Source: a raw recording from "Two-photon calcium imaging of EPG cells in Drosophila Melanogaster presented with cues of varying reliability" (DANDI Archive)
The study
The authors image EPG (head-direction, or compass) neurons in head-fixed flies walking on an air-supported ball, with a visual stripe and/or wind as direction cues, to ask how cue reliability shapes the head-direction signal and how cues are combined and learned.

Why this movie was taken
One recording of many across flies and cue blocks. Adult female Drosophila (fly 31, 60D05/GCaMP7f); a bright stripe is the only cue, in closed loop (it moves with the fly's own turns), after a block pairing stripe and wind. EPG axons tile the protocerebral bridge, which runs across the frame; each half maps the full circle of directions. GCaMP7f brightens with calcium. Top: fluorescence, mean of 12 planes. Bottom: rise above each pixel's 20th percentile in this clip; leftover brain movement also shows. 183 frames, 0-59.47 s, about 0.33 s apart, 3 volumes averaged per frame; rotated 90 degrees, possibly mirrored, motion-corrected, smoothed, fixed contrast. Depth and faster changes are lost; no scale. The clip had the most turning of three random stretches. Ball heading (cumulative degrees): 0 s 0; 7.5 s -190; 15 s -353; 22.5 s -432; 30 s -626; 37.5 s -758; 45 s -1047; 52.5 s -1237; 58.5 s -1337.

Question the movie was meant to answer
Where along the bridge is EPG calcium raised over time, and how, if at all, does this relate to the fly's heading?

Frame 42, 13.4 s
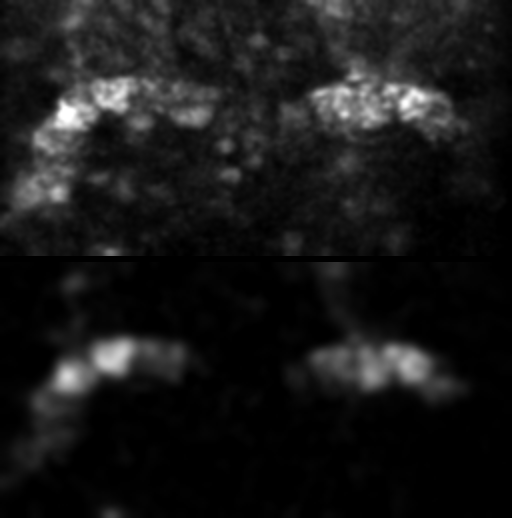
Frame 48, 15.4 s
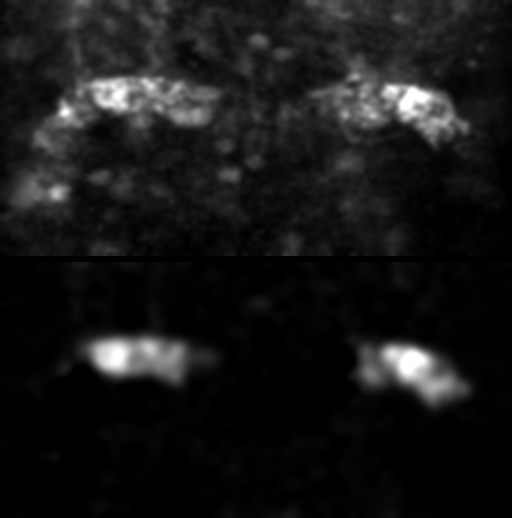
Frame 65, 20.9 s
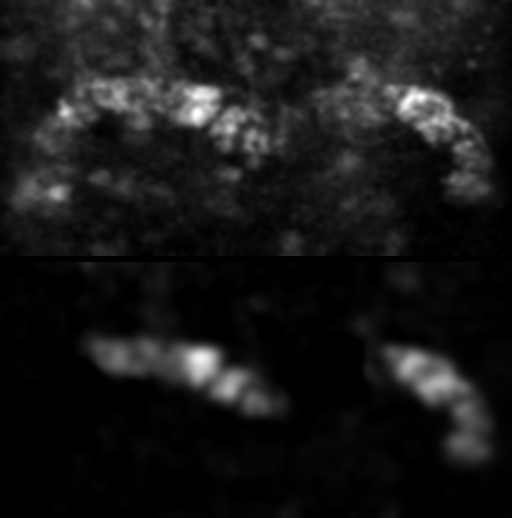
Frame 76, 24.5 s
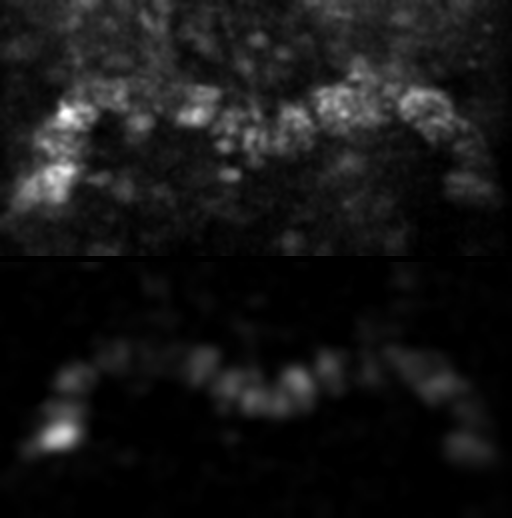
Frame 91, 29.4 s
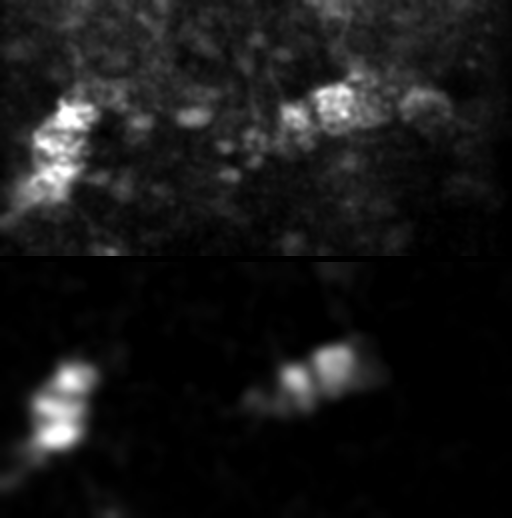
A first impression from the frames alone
The compass stalls or slips back, then moves abruptly, at nearly the same heading on three laps. Near +58 degrees (-302 at 12 s) the second half's midline glomeruli weakly refill at 11.8-12.1 s, then the bump advances fast by 13.4 s (-326 = +34). Near +55 (interpolated, about 32.3 s) the bump has slipped to the seam, and it relocates across the map by 33.3 s (-695 = +25 at 33 s). Near +55 (interpolated, about 44.5 s) it sits at the seam with midline glomeruli recruited, and it relocates by 45.4-45.7 s (-1047 = +33 at 45 s). The two large corrections share start zone, end zone and heading, and the first lap shows a milder version. This suggests a locally warped or discontinuous stripe-to-compass map, so that the bump clings to one learned position and then switches to the next. It could also reflect two competing offsets, one left from the preceding stripe-wind pairing. The movie ends with the bump sliding toward the seam after heading was +103 at 58.5 s, which may be the start of another cycle, but heading at 59.5 s is unknown.

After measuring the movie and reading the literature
Fly compass lags, then catches up, inconsistently
In one walking fly, on 2 of 3 laps, the brain's compass signal fell behind the fly's turning and then moved ahead quickly near the same heading; an earlier lap was nearly smooth, a later recrossing showed no such move, and similar jumps occurred at other headings, so a fixed break in the compass map is not established.

Three checks that the map claim needs could not be run: full-rate heading, stripe azimuth, and this fly's other trials. The checks that could be run came out mostly against it.

The compass bump in this fly follows heading loosely (offset vector strength 0.67). Within that, the first reader noticed something real on 2 of 3 laps. On lap 2, as heading went from +80 to +25, the bump slid backward from about 10 to 316 degrees and then appeared near 175 degrees within two or three frames, while net heading no longer changed. On lap 3 it stayed near 0 degrees during about 60 degrees of turning, then reached 173 degrees in a second, with 21 degrees of net turning. Raw frames show both, and other ROI sizes and normalisations agree. Averaging three volumes and slow indicator decay could make a fast sweep look like two lit sites, so a true jump is not proved. They could not make the stall. A brief out-and-back turn between heading samples is not excluded.

Is this a property of one heading? In favour, the bump advances at least 124 degrees in the 75-degree window centred on +60 on 3 of 3 laps, and it moves back steeply when heading reverses at 46.5-48 s. Time-shifted data do not match the first result at that heading, but p = 0.14 once any heading may be chosen. The 15-48 s stretch looks heading-locked, but I chose it after seeing the data.

Against, lap 1 is close to gradual. At 48-49 s heading went from +30 to about -4 and the bump stayed at 57-85 degrees, where earlier passes gave 140-175. Only 3 of 10 single-frame steps over 60 degrees fall in the zone, which holds 27% of frames. Large errors are not significantly enriched (5/11 against 7/28, p = 0.26), the whole-clip test gives p = 0.18, and a warped map predicts held-out laps worse than a constant on 4 of 4. The bump also rests near 90 degrees, so there is no forbidden zone.

Neither of two other movies measured shows such steps, but heading zero is arbitrary in each clip and tracking was poor, so this is weak.

I infer an imprecise compass that lags and is intermittently corrected. The correction by the stripe, and the idea that it passes through an unseen sector (150-210 degrees in PMC9729112), are untested. The source paper quantifies imperfect tracking and offset changes after pairing; I found no passage on heading-locked stalls. What remains is a description from one fly, not a finding about compass maps.

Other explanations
1. Fixed, locally steep stripe-to-compass map (about 20%). For: at least 124 deg advance per 75 deg on 3 of 3 laps, backward move on the 46.5-48 s reversal, post-hoc windows. Against: corrected p = 0.14, whole-clip p = 0.18, lap-to-lap prediction fails 4 of 4, bump stayed at 57-85 deg as heading went from +30 to about -4 at 48-49 s. The strictly discontinuous form is weaker still: the bump also rests near 90 deg at 55.5-57 s and at 47.4-48 s.
2. Two competing offsets or hysteresis left from stripe-wind pairing (about 10%). For: cross-fade on lap 2, history dependence near +25. Against: lap 3 sweeps through intermediates; no matched before/after comparison.
3. Fast real turns hidden between the 1.5 s heading samples (about 12%). For: amplitude falls in intervals with more turning (rho -0.38, p 0.016); out-and-back turns could make the lap-2 slip. Against: net turning was 1 and 21 deg during the two relocations; tracking error itself is not correlated with net turn (rho 0.17, p 0.30).
4. Imaging or decoding artefact (about 3%). Averaging three volumes plus slow indicator decay can make a fast sweep look like two lit sites, so the cross-fade is not proof of a jump. Plane averaging and excerpting cannot make the 1 s stall, but excerpting leaves only three laps and the clip was picked for most turning.

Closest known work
Nearest: PMC12321575 (opened, passages): the source of these data; same imperfect tracking and offset change after pairing; does not, in the passages read, analyse heading-locked lag or jumps. What is left as new is only that description, on 2 of 3 laps of one fly.
PMC9729112 (opened, passages): EPG bump and a stripe; excludes stripe positions 150-210 deg as unseen; slow drift and abrupt changes of preferred cue position, the latter often with ExR2 stimulation or dopamine. No lap-by-lap catch-up in the passages read.
PMC5328262 (opened, passages; model): 270-degree arena mapped onto the whole ring, and transitions between mappings with two stripes. Related warping, but from an arena gap or two stimuli.
PMC9286743 (abstract only): learned quasi-continuous fly ring attractor.
PMC11446847 (opened): passages read concern visual pathway anatomy, not this behaviour. PMC4704792 and PMC7753972 were not in the open collection.

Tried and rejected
PCA circular coordinate for the bump (not a clean ring). Phase from position along a traced midline (period 306 px, vector strength 0.66): same picture, replaced by glomerular ROIs. Lag scan: offset strength peaks weakly at 0.16-0.33 s, so one fixed lag does not explain the stalls. Leave-one-lap-out heading maps: worse than a constant on 4 of 4 laps; pairwise: better in 2 of 12, worse in 10. Unwrapped bump position: unreliable where amplitude collapses. In my first version I said that a one-to-one map cannot give these positions; with heading sampled every 1.5 s and lag unknown, that was too strong and is withdrawn.

